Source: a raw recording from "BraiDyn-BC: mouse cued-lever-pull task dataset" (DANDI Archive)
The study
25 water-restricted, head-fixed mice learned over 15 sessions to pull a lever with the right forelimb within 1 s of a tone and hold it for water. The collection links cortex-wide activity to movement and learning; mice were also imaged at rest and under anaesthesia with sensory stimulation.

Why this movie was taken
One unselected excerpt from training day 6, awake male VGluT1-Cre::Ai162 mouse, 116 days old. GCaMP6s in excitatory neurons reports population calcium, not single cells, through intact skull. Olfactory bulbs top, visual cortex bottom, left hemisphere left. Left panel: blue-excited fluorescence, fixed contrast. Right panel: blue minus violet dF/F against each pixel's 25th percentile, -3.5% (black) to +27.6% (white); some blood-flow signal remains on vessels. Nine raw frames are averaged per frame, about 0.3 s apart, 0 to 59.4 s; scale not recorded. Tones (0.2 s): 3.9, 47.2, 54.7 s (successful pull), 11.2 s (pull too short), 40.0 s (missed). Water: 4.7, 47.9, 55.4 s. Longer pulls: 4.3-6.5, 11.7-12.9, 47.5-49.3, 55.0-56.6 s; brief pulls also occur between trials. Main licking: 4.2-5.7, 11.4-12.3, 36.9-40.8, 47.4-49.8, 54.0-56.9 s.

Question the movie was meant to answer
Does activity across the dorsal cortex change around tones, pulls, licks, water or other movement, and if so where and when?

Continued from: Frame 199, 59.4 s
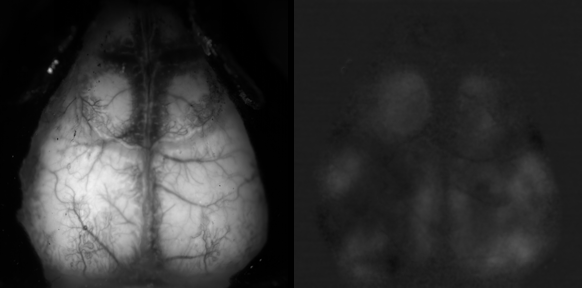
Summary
Excitatory neurons of the dorsal cortex, linked by thalamic, callosal and long-range connections, work as regional groups that switch within a second or so. GCaMP6s reports their pooled calcium and lags their firing. Quiet periods retained small local foci (24.9 s). Around long pulls, frontal and lateral somatosensory cortex became active on both sides, and central, probably limb and trunk, cortex peaked later (5.1-6.3, 12.6-12.9, 48.3-50.7 and 56.1-57.3 s).

Central somatosensory cortex also rose on both sides around each brief pull between trials, weakly for momentary ones (21.1, 23.4 and 26.1 s) and strongly when pulls came with much body movement (34.6-35.7 and 42.2-44.1 s). Posterior bursts behaved differently: they joined visual, retrosplenial and medial frontal cortex at 28.8-29.1 and 31.5-32.4 s without a tone, lick or preceding pull, and more followed during uncued licking (38.4 and 39.9 s). Left visual cortex fell to baseline by 45.6 s, stayed inactive through the next pull and surged at 50.7-51.0 s. By 59.4 s a weak frontal, midline and posterior pattern remained. Most patterns were bilateral, with unequal strength on the two sides.

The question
Largely yes for movement, only partly for tone and water. All four long pulls raised frontal and lateral somatosensory cortex, and central somatosensory cortex peaked 0.3-2.4 s after frontal cortex. All ten brief pulls were followed within about 0.6 s by a bilateral central somatosensory rise of roughly 2-10 percentage points, and the same mouse at rest showed such rises on average. Central signal followed body movement over the minute (correlation about 0.7-0.75 in 2 s averages), visual cortex much less. Lick bouts came with frontal and lateral rises (46.5, 54.0 s). The failed pull recruited widespread cortex (12.6 s), so water is not required.

Frontal cortex stepped up within about 0.5 s of the tones at 3.9, 11.2 and 40.0 s. The last was missed, licking was already under way, and the frontal level still matched the first two trials, so a tone response is possible. It is not shown: a similar step came with a brief pull at 33.0 s, and activation preceded the tones at 47.2 and 54.7 s. No consistent left bias marks the right-paw pull. Tone, lick, pull and arousal overlap too closely in five trials to be separated.

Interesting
1. Posterior bursts recurred about 3 s apart with nearly the same map (29.1, 32.1 s) while body movement was low, and resting recordings of this mouse show the same pattern. This could be a recurring network event independent of the task. The pattern is fairly certain, its cause is not. Central somatosensory cortex looked slightly low in these bursts, but its uncorrected fluorescence did not fall, so inhibition there is unproven. Test with longer rest recordings, eye and face video, and local electrical recording.

2. The missed tone was followed by a bilateral visual burst and a frontal step without a pull (39.9-40.2 s). Tone-evoked arousal or a prepared but withheld pull could explain the frontal part; the visual part may be a coincidental burst. Confidence is low with one missed trial. Test with many missed tones aligned to tone onset, silent catch trials, and pupil video.

3. Olfactory bulb signal was raised during movement-related central somatosensory activity (18.9, 35.7, 45.0 s) and dipped in the posterior bursts. The pairing with central cortex was also present at rest, and sniffing coupled to body movement could explain it. Confidence is low to moderate, since motion or blood flow could contribute. Test with nasal airflow recording and calcium-independent fluorescence controls.

